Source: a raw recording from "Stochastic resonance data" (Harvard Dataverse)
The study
The authors combined perforated-patch current clamp with calcium imaging in isolated rabbit sinoatrial node (heart pacemaker) cells, injecting sine-wave or noise currents of different amplitudes to examine whether stochastic resonance plays a role in these cells.

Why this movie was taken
It is one of forty recordings, not chosen for what it shows and possibly uneventful; some may be repeat trials on one cell. There is no stimulus for 0-10 s (frames 1-250), the movie's own baseline; white-noise current of listed amplitude 25 pA is injected through the patch pipette for 10-20 s (frames 251-500). No drug is listed. Left: calcium indicator fluorescence (dye not recorded), grey, fixed contrast, gamma 0.75. Right: same field as smoothed dF/F, black 0 to white 0.51, gamma 0.8, relative values only; F is each pixel's slowly varying 25th percentile, floored at the field median. 500 frames, 40 ms each, each averaging 4 camera frames (100/s, inferred), so faster events are blurred. Stimulus timing comes from the protocol and is consistent with the voltage trace, which is not shown. Pixel size unknown. Other cells or debris may be in view; no label marks the patched cell. Movement or focus shifts also appear in dF/F; straight steps or fine grids are probably camera artefacts. The stack may have been filtered in time.

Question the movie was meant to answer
Does the cell's calcium activity differ between the period without stimulus and the period with noise current, and if so, how?

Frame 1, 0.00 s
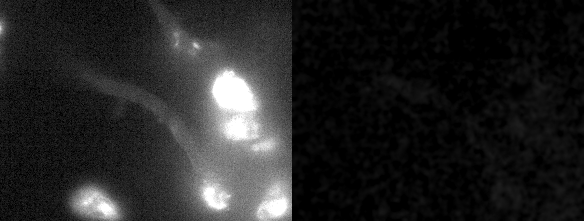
A long, thin, gently curved cell crosses the field, with the slender spindle shape typical of an isolated sinoatrial node cell, and it is probably the one under study, although nothing marks the patch. In such cells, known from other work, two coupled oscillators set the beat. Between beats, ryanodine receptors on the sarcoplasmic reticulum release small local puffs of calcium; the sodium-calcium exchanger extrudes that calcium and carries inward current, which joins the funny current and calcium channel currents to bring the membrane to threshold. L-type channels then open, a whole-cell calcium transient follows, and SERCA refills the store. Noise current from 10 s will ask whether random voltage jitter can help a weak or irregular pacemaker reach threshold.

At this moment the spindle cell sits near its low-calcium level: its indicator signal is dim and its dF/F barely rises above background, with only a faint patch along its upper stretch that could be residual calcium or noise. It may be between beats or not beating at all; one frame cannot say. The intensely bright, rounded bodies nearby are probably contracted, calcium-overloaded or dying cells, whose steady brightness gives almost no dF/F and spreads out-of-focus haze over their surroundings.

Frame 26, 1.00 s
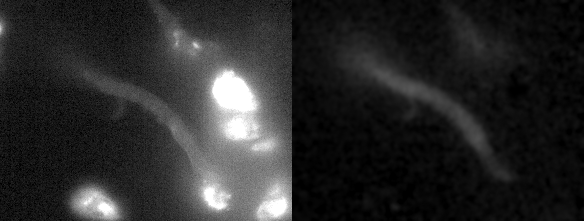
The spindle cell fires a spontaneous whole-cell calcium transient with no current injected, so it is beating and not quiescent. From about 0.52 s calcium begins to rise in separate patches, first on the upper and then also on the lower stretch, and by 0.72 s a weak glow runs along most of the cell, about a tenth of the coming peak. This patchy build-up fits late-diastolic release from ryanodine receptors, though its last moments may be the foot of the upstroke. By 0.76 s the full length has lit almost together, within one 40 ms frame, too fast for a creeping calcium wave, which suggests an action potential opening L-type channels and triggering release throughout the cell. The short side process brightens too, so it probably belongs to this cell.

Calcium peaks near 0.84 s, when the lower part shifts and wrinkles slightly, probably from weak contraction. Its weaker dF/F may partly reflect haze raising the baseline. By 1.00 s most of the signal has gone, as expected when SERCA and the sodium-calcium exchanger clear calcium.

The cell above beats twice, peaking at 0.20 s while the spindle stays near its resting level, and again at 0.88 s, starting about 0.05 s after the spindle. It may keep its own rhythm.

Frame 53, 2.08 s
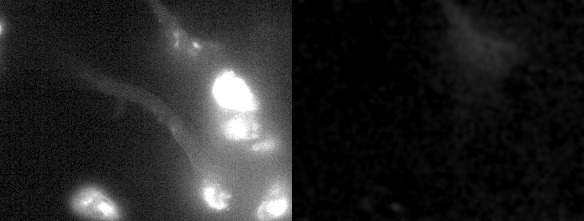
The spindle cell finishes clearing its beat by about 1.2 s and then stays in a long diastole while its upper neighbour beats, which strengthens the earlier guess that the two keep separate rhythms. No whole-cell transient follows, leaving more than 1.2 s since the peak near 0.84 s. It is therefore probably beating slowly or irregularly, with its release and membrane currents not yet bringing it to threshold. A compact spot at the upper end at 1.84 s could be local ryanodine receptor release, but it is weak, lasts about one frame and does not grow into a beat; the fainter signal near 1.5 s cannot be separated from the neighbour's haze.

The upper cell peaks at about 1.48 s, returns to baseline by about 1.76 s as calcium is cleared, and rises again by 2.08 s, a cycle of about 0.6 s. Its broad halo is probably out-of-focus light. The spindle follows neither beat, so the cells show no sign of tight electrical coupling.

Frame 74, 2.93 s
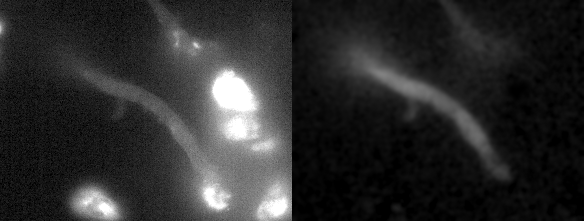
The spindle cell fires a second spontaneous beat, about 2.0 s after the transient near 0.84 s. That is slow for a rabbit sinoatrial cell; one imaging study of such cells kept only those cycling faster than 0.5 s [PMC3695077]. Its calcium stays flat through 2.61 s. At 2.65 s a faint patch appears on the middle stretch, and at 2.69 s a glow covers the upper and middle stretches. It again fits late ryanodine receptor release feeding the exchanger current, but could equally be the foot of the upstroke. By 2.73 s the whole cell is lit, as an action potential would do, and calcium peaks near 2.81 s. The lower part shifts and notches at 2.85 s, probably contraction, and by 2.93 s calcium has fallen steeply as SERCA and the exchanger remove it.

The upper cell brightens too, from about 2.7 s, almost together with the spindle as it did near 0.84 s. The spindle's beats thus coincide with about every third beat of its neighbour, which weakens my claim of independent rhythms, though two coincidences may be chance.

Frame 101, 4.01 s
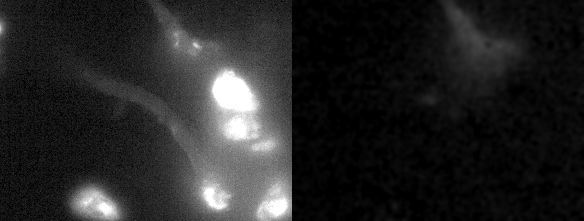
The spindle cell rests in another long diastole and, at 4.01 s, probably shows a local calcium release. A small, discrete spot appears on its middle stretch, standing out from flicker and from the neighbour's halo while the rest of the cell stays dark. This fits a cluster of ryanodine receptors opening together without recruiting neighbouring clusters. It is a better candidate than the earlier faint patches, but one moment cannot show whether it fades, spreads or precedes a beat. The sodium-calcium exchanger would turn such release into a little inward current; so far the cell has not fired, and no whole-cell transient follows the last beat, which peaked about 1.2 s ago and cleared by about 3.1 s.

The upper cell beats at about 3.45 s, clears its calcium by 3.69 s, and rises again by 4.01 s, keeping its roughly 0.6 s rhythm. The spindle again follows neither beat, so any coupling is not one-to-one.

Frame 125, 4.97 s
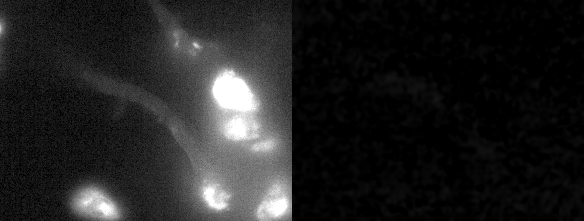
The spindle cell releases calcium locally without firing, then stays quiet until 4.97 s, when its calcium may be starting to rise. The spot on its middle stretch is still there at 4.05 s but has faded by about 4.1 s, without spreading or leading into a beat. Its brief life fits one small group of ryanodine receptors whose calcium is soon removed, and the exchanger current it carried was evidently too little to bring the membrane to threshold. At 4.97 s a faint glow follows the upper and middle stretch, with a weaker patch lower down, and the upper cell is now dark, so its halo cannot explain this. It resembles the glow before the last beat and may be late-diastolic release or the foot of an upstroke, but it is barely above flicker and seen only once.

The upper cell completes the beat that began by 4.01 s and beats again, peaking near 4.65 s and clearing by about 4.97 s, on the same 0.6 s cycle. This is its third beat since the shared one near 2.8 s, yet the spindle did not join it, which weakens the one-in-three link I suggested.

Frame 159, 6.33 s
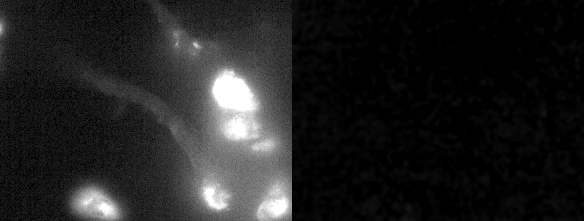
The spindle cell fires its third spontaneous beat, so the faint glow at 4.97 s led straight into a transient. The whole cell and its side process light by 5.01 to 5.05 s and calcium peaks near 5.09 s, about 2.3 s after the last beat. The rise spans the cell within one 40 ms frame, as an action potential opening L-type channels would produce, so the preceding glow was probably at least partly the foot of the upstroke. The lower edge notches at the peak, probably from contraction. Calcium falls below half by 5.21 s and below a tenth by about 5.33 s, as SERCA and the sodium-calcium exchanger remove it, and stays at the diastolic level to 6.33 s with no local release above flicker.

The upper cell stays dark while the spindle peaks, then beats near 5.33 and 5.97 s, holding its roughly 0.65 s cycle. The spindle fired about midway between two of its beats, so it does not need the neighbour to trigger it. The neighbour's darkness during this bright transient also shows that stray light from the spindle does not create the apparent shared beats seen earlier.

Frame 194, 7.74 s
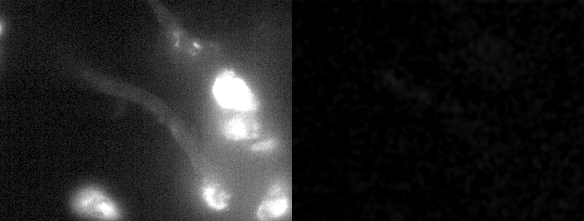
The spindle cell releases calcium locally in mid-diastole without beating. From about 6.57 s a weak signal appears along it, partly hidden by the neighbour's halo. At 6.81 s, when the neighbour has almost cleared, a distinct spot lights on the upper stretch; by 6.89 s release extends to the middle stretch and a second patch appears lower down, and all has faded by about 7.05 s. At its brightest the signal reaches about 3% dF/F locally, well above flicker. This looks like a wavelet, with ryanodine receptor clusters recruiting their neighbours over part of the cell. The sodium-calcium exchanger should turn it into inward current, but evidently too little, or too early, to bring the membrane to threshold. Weak spots recur on the upper stretch at 7.17 and 7.33 s, hinting at a favoured release site. At 7.70 s another small spot appears there, and by 7.74 s a faint glow lies along the upper and middle stretch; this could be late release or the foot of an upstroke. No whole-cell transient occurs in this interval.

The upper cell beats near 6.61 and 7.25 s, keeping its 0.6 s cycle. A faint haze there at 7.74 s suggests its next rise is starting alongside the spindle's.

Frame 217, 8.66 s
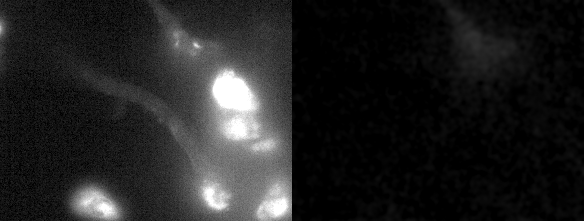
The spindle cell fires its fourth spontaneous beat, so the spot at 7.70 s and faint glow at 7.74 s did lead into a transient. By 7.78 s the full length is lit, and calcium peaks near 7.90 s with the side process bright and the lower edge notched, probably by contraction, as an action potential recruiting release throughout would produce. The beat comes about 2.8 s after the last, so the intervals have lengthened from 2.0 to 2.3 to 2.8 s. The signal is down to about a third by 8.02 s and a tenth by 8.10 s, as SERCA and the sodium-calcium exchanger clear it. A small spot that precedes the spreading glow strengthens the case for late-diastolic ryanodine receptor release, without excluding the foot of the upstroke.

The upper cell rises at the same moment, peaking near 7.90 s, and beats again at about 8.50 s on its 0.6 s cycle. This third near-simultaneous start keeps weak, intermittent coupling possible, although the beat near 5.1 s had no partner. The spindle ignores the 8.50 s beat, perhaps because it fired too recently to be excitable.

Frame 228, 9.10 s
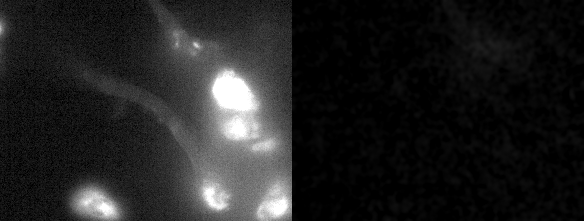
The spindle cell remains in diastole, with no whole-cell transient and no local release above flicker, about 1.2 s after its beat near 7.9 s. Its store is probably refilling while its membrane drifts slowly toward threshold, though neither can be seen here. If the baseline intervals of 2.0 to 2.8 s recur, its next spontaneous beat would fall between about 9.9 and 10.7 s, so a single beat soon after the noise starts at 10 s could not be credited to the current.

The upper cell finishes clearing calcium from its 8.50 s beat, with only a trace left at 8.74 s and none visible by 8.82 s, as SERCA and the sodium-calcium exchanger would do. It stays flat through 9.02 s, then glows weakly again at 9.10 s. This is probably the foot of the next transient, about 0.6 s after the last, and supports its steady cycle. Any release during the flat phase was too small to detect.

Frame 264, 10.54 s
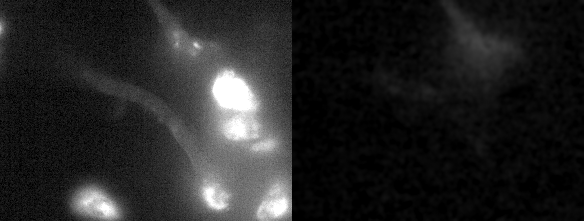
The spindle cell releases calcium locally around the onset of the noise current without beating. A small spot on the upper stretch at 9.90 s and a faint glow on the upper and middle stretch at 9.98 s, just before the current starts, give way to a discrete spot on the middle stretch at 10.14 s, which becomes longer and weaker at 10.22 s and is gone by 10.30 s. Like the wavelet near 6.9 s, this fits neighbouring ryanodine receptor clusters recruiting one another briefly, with too little exchanger current to reach threshold. As the activity began before 10 s, the noise cannot be credited with starting it.

No beat occurs between 9.10 s and now, so the cell is already about 2.6 s past its last peak. At 10.54 s a glow returns along the upper and middle stretch, with a trace lower down, resembling those before earlier beats. Release may be building again or an upstroke starting, with or without help from the current.

The upper cell beats near 9.18, 9.86 and 10.50 s, so it keeps its roughly 0.6 s rhythm across the onset.

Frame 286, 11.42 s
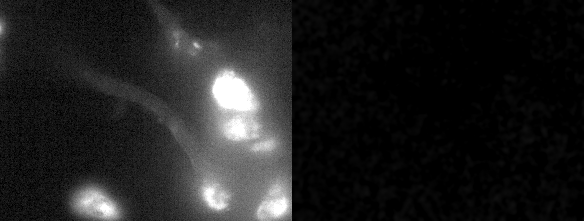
The spindle cell fires its first beat during the noise current, and the glow at 10.54 s was again followed at once by a whole-cell transient. By 10.58 s the full length is lit, and calcium peaks near 10.66 s with the side process bright, as action-potential-triggered release would produce. It falls below half by 10.78 s and is near baseline by 11.02 s, so removal by SERCA and the exchanger looks as quick as before the current. The beat comes about 2.8 s after the one near 7.9 s, as long as the longest baseline interval, so the noise has not hastened it, though one beat cannot test its effect.

The upper cell was already at its peak near 10.50 s, about 0.17 s ahead by onset, whereas it brightened slightly after the spindle near 0.84 s; this changing order argues against it simply driving the spindle. It beats again at about 11.14 s, on its usual 0.6 s cycle, and the spindle does not follow. A tiny spot on the spindle's middle stretch at 11.18 s barely exceeds flicker.

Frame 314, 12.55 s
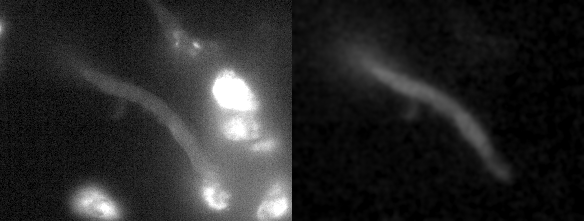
The spindle cell first makes a failed start and then fires its second beat under noise current. From 11.78 to 11.86 s its calcium rises weakly, strongest on the upper stretch but along much of its length, to only about 7% of a full transient, and is gone by 11.94 s. It is the largest signal between beats so far. It may be nearly synchronous ryanodine receptor release, or the current may have depolarised the membrane enough to open a few L-type channels without an action potential; calcium alone cannot tell. It begins during the upper cell's beat near 11.74 s, so a small coupled push is also possible.

About 0.5 s later the cell is dark at 12.22 s, glows along most of its length at 12.30 s and peaks near 12.42 s, an even and abrupt start that fits the foot of an action-potential-triggered transient. The lower part wrinkles by 12.46 s, probably from contraction, and calcium falls steeply by 12.55 s as SERCA and the exchanger clear it. The interval is about 1.75 s, shorter than any of the 2.0 to 2.8 s intervals seen before, though it is only one.

The upper cell starts first, faintly at 12.22 s, and peaks near 12.34 s.

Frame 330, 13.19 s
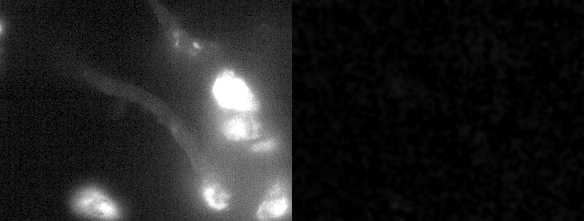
The spindle cell finishes clearing its second beat under noise and returns to diastole. Its calcium is only a faint trace by 12.67 s and indistinguishable from background along most of the cell by 12.75 s, roughly 0.35 s after the peak. Its transient stays above half height for about 0.2 s, like the earlier beats, so the current has not visibly altered removal by SERCA and the sodium-calcium exchanger. A faint patch on its upper stretch at 13.07 and 13.19 s barely exceeds flicker and is not convincing local release.

The upper cell beats alone, just detectable at 12.87 s, strong at 12.99 s and cleared by 13.19 s, about 0.6 s after its last beat. The spindle again skips a beat soon after its own, perhaps because its calcium release or membrane currents have not recovered, or because the cells are simply uncoupled. Four of the spindle's six beats so far started within about 0.05 s of one of the neighbour's, but the neighbour beats so often that some near-coincidences are expected by chance; weak coupling stays open, not shown.

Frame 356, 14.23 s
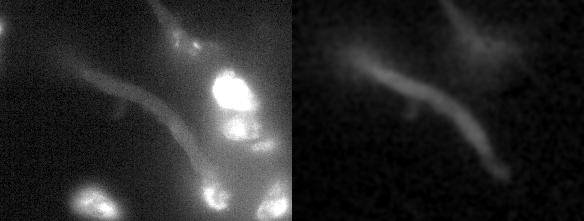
The spindle cell fires its third beat under noise, about 1.7 s after the one near 12.42 s, with none in between. A compact patch on the upper stretch at 13.35 s, fading by about 13.4 s, is probably local ryanodine receptor release that leads nowhere. At 13.95 s separate weak patches appear on the upper and lower stretches; by 13.99 s a glow runs along most of the length, and calcium is high throughout by 14.07 s. The final rise is again action-potential-triggered, but the patches just before it fit late-diastolic release, or an uneven foot of the transient. The lower edge notches at 14.07 to 14.15 s, probably from contraction, and the signal falls sharply by 14.23 s as SERCA and the sodium-calcium exchanger clear calcium. Two successive intervals near 1.7 s are shorter than the 2.0 to 2.8 s seen before the current, but two intervals are too few to call this a noise effect.

The upper cell beats alone near 13.55 s, clears by 13.75 s and brightens again only at about 14.1 s, after the spindle. It led faintly at 12.22 s, so the order has reversed again, arguing further against it pacing the spindle.

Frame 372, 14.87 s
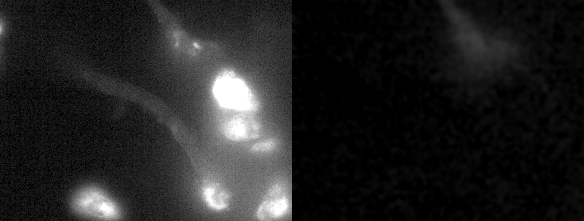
The spindle cell finishes clearing its third beat under noise and settles into diastole. Calcium is high throughout at 14.23 s, a faint trace by 14.35 s and within flicker by 14.43 s, about 0.35 s after the cell lit up. That resembles earlier beats, so removal by SERCA and the sodium-calcium exchanger still shows no visible effect of the current. The noise continues through this pause, yet no second beat follows. The membrane is probably too far from threshold, or its channels not recovered enough, for the jitter to trigger one.

A small, weak patch appears on the upper stretch at 14.75 s and is gone by 14.87 s. It lies where similar faint patches appeared before, so it may be ryanodine receptor release from a favoured site, but it is only just above flicker.

The upper cell clears its beat by 14.43 s, starts rising again at 14.67 s and is bright at 14.75 s. Its roughly 0.6 s rhythm holds, and the spindle again does not follow.

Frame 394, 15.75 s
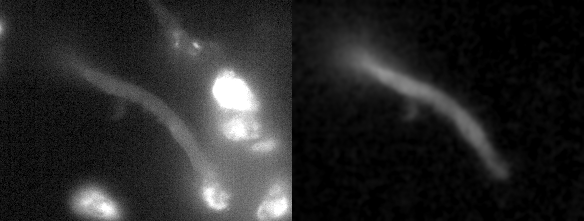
The spindle cell fires its fourth beat under noise, about 1.5 s after the last, the shortest interval yet. Its calcium is still flat at 15.51 s, yet high throughout the cell and its side process by 15.59 s. So sudden and uniform a rise fits an action potential opening L-type channels, with no visible local release just beforehand. Calcium peaks near 15.63 s, the lower edge notches by 15.67 s, probably from contraction, and the signal falls to about half by 15.75 s as SERCA and the exchanger clear it.

A faint patch on the upper stretch at 15.11 to 15.27 s lies near the favoured site suggested earlier. It may be weak ryanodine receptor release, but fades before the beat.

Intervals of about 1.75, 1.7 and 1.5 s are all shorter than the three baseline intervals of 2.0, 2.3 and 2.8 s, which hints at faster beating under noise, but the numbers are small and slow drift is possible.

The upper cell starts near 15.35 s and is already clearing when the spindle fires, so their relative timing remains variable.

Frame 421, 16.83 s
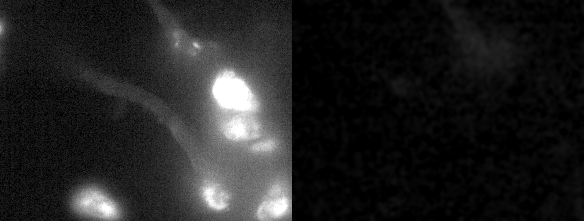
The spindle cell rests after its fourth beat under noise, and by 16.83 s it may be releasing a little calcium locally. SERCA and the sodium-calcium exchanger bring its signal below a tenth of the peak by about 15.87 s, and it is at the diastolic level by 16.19 s. No second transient follows in this interval, about 1.2 s since the peak, despite the continuing noise.

A weak streak on the middle stretch at 16.51 s lasts only one frame and is close to flicker. The compact patch at 16.83 s, already faintly present at 16.79 s, is somewhat clearer and lies on the upper stretch, near the favoured site suggested earlier, so a ryanodine receptor cluster is plausible. Whether it spreads or precedes a beat is still open.

The upper cell beats near 16.11 s and clears by 16.35 s, then beats again, rising by 16.67 s and falling by 16.83 s. Its rhythm stays near 0.6 s, and the spindle again does not follow.

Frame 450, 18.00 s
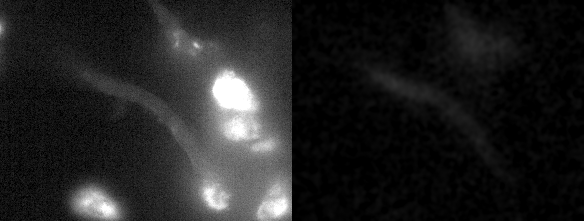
The spindle cell releases calcium locally several times and then begins another beat. The patch seen at 16.83 s lengthens along the upper and middle stretch at 16.87 s and fades by about 16.95 s. Release restarts at the same upper site at 17.11 s, reaches the middle stretch by 17.23 s and flares again at 17.39 to 17.43 s, then dies away without a beat; a small middle-stretch spot at 17.68 s also fades within a frame or two. At 17.92 s a compact patch lights on the upper stretch, grows down the cell by 17.96 s, and by 18.00 s a dim glow covers most of the cell. This is the clearest local-then-whole-cell sequence so far, as expected if ryanodine receptor release feeds exchanger current that helps the membrane reach threshold. The noise current could equally have triggered the firing, and the patch could be an uneven start of the transient.

The recurring site strengthens the case for a favoured cluster, and its failures show that not every release leads to a beat. No beat occurred between 16.83 s and now, so this interval is about 2.5 s, which weakens the hint of steadily faster beating under noise.

The upper cell peaks near 17.39 s and rises again by 18.00 s, keeping its rhythm.

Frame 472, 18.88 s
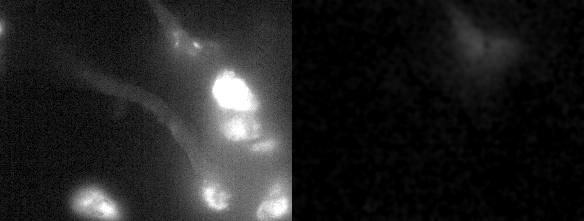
The spindle cell completes the beat that began at 18.00 s, its fifth under noise. Calcium is high along the whole cell by 18.04 s and peaks near 18.12 s, as expected from action-potential-triggered release. At 18.24 s it is already below half, though still clear in the side process; it drops further by 18.32 s and is within flicker by 18.48 s. This course closely resembles the beat near 14.11 s, so SERCA and the sodium-calcium exchanger still seem unaffected by the current. The match also suggests that the dim glow at 18.00 s was the upstroke's foot, leaving the patch at 17.92 s and its spread at 17.96 s as possible preceding local release.

From 18.48 s the cell rests without convincing local release, despite continuing noise.

The upper cell peaks near 18.08 s, almost together with the spindle, and is nearly cleared at 18.24 s. It beats again alone, rising faintly at 18.64 s, peaking near 18.76 s and declining by 18.88 s. Two cycles since 17.39 s average nearly 0.7 s, slightly slower than before, and the spindle again does not follow.

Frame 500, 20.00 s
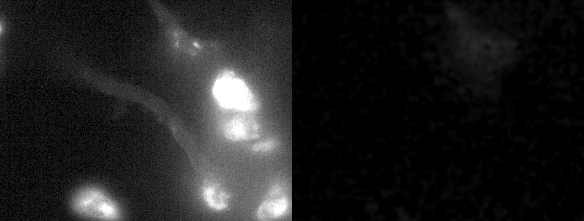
The spindle cell fires its sixth beat under noise, about 1.3 s after the last, the shortest interval yet. It is dark at 19.28 s and lit along its full length and side process by 19.32 s, with no local release visible in the frames just before, so an action potential set off release throughout without any calcium build-up that can be resolved here. Calcium peaks near 19.40 s, and by 19.44 s the lower edge notches, probably from contraction. It drops steeply by 19.52 s and is within flicker by 19.76 s, so SERCA and the exchanger clear it much as before.

The upper cell brightens only weakly, just after the spindle lights, then begins another rise at 20.00 s.

Noise intervals range from about 1.3 to 2.5 s and average about 1.75 s, against 2.0 to 2.8 s, averaging about 2.35 s, before the current. The cell's beating continues, still irregular and probably somewhat faster, with similar transients and no clear change in local release. Three baseline intervals, one trial and no recovery period prevent attributing this to noise or stochastic resonance.

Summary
In sinoatrial node cells, known from other work, local ryanodine receptor release and membrane currents bring the membrane to threshold; L-type channels then trigger whole-cell release, and SERCA and the sodium-calcium exchanger clear the calcium. Here the spindle cell beat spontaneously but slowly and irregularly, at about 0.84, 2.8, 5.1 and 7.9 s before the current, and 10.7, 12.4, 14.1, 15.6, 18.1 and 19.4 s during it. Each transient filled the cell within about one 40 ms frame, stayed above half height for about 0.2 s and was largely cleared within 0.3 s of its peak, often with slight wrinkling that was probably contraction. Between beats the cell sometimes released calcium locally without firing, most clearly near 4.0, 6.9, 10.1, 11.8 and 17.1 to 17.4 s. Faint glows or patches came just before several beats, but some beats, such as those at 15.6 and 19.4 s, rose with no visible warning. The upper cell beat about every 0.64 s throughout.

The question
The movie answers partly. The spindle cell beat four times in the 10 s without current and six times during noise. Intervals averaged about 2.35 s before (2.0, 2.3, 2.8) and 1.75 s during (1.75, 1.7, 1.5, 2.5, 1.3); the interval spanning onset was 2.8 s. About one in fourteen random reshufflings of these intervals gives as large a slowing before the current, so chance remains possible, and beating was not more regular. Transient width and peak height looked unchanged. Local release showed no clear change either: the clear events fell in both periods. One short trial without recovery cannot establish noise as the cause, or stochastic resonance, and no mark shows which cell was patched.

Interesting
First, the spindle's intervals lengthened before the current (2.0, 2.3, 2.8 s) and shortened after the first beat under noise. Noise may have helped a slowing pacemaker, but with so few beats spontaneous wandering is equally possible. Another recording in this dataset at 25 pA (607) shows a similar pattern, three beats before noise, none after about 3.3 s, then six during it; a fast regular cell at 50 pA (598) kept its rate and became less regular. Confidence is low; repeat trials with sham periods, recovery and several amplitudes, with voltage, would test it.

Second, the upper cell kept its faster rhythm across onset, arguing against a general change in bath or temperature. Yet seven of the spindle's ten beats started within about 0.08 s of one of the upper cell's, where about 2.5 would be expected from unrelated rhythms. The order varied, and the beat at 5.1 s fell midway between two upper beats, so the upper cell does not pace the spindle. Weak, intermittent coupling is therefore possible, with low to moderate confidence because ten beats are few. Dual patch recording or a gap junction blocker would test it.

Third, local release often failed to trigger a beat. Near 6.9 and 17.2 s it spread from the upper toward the middle stretch and died out, and at 11.8 s calcium rose weakly along much of the cell, to about 7% of a full transient; yet at 17.92 s a patch on the upper stretch grew into a beat. This could mark a favoured ryanodine receptor cluster in a cell whose release is only loosely tied to its membrane, while the 11.8 s rise could instead be a subthreshold response to the current. Confidence is moderate that local release is real and low about its cause. Faster confocal imaging with ryanodine, voltage recording, and voltage clamp to prevent action potentials would test it.

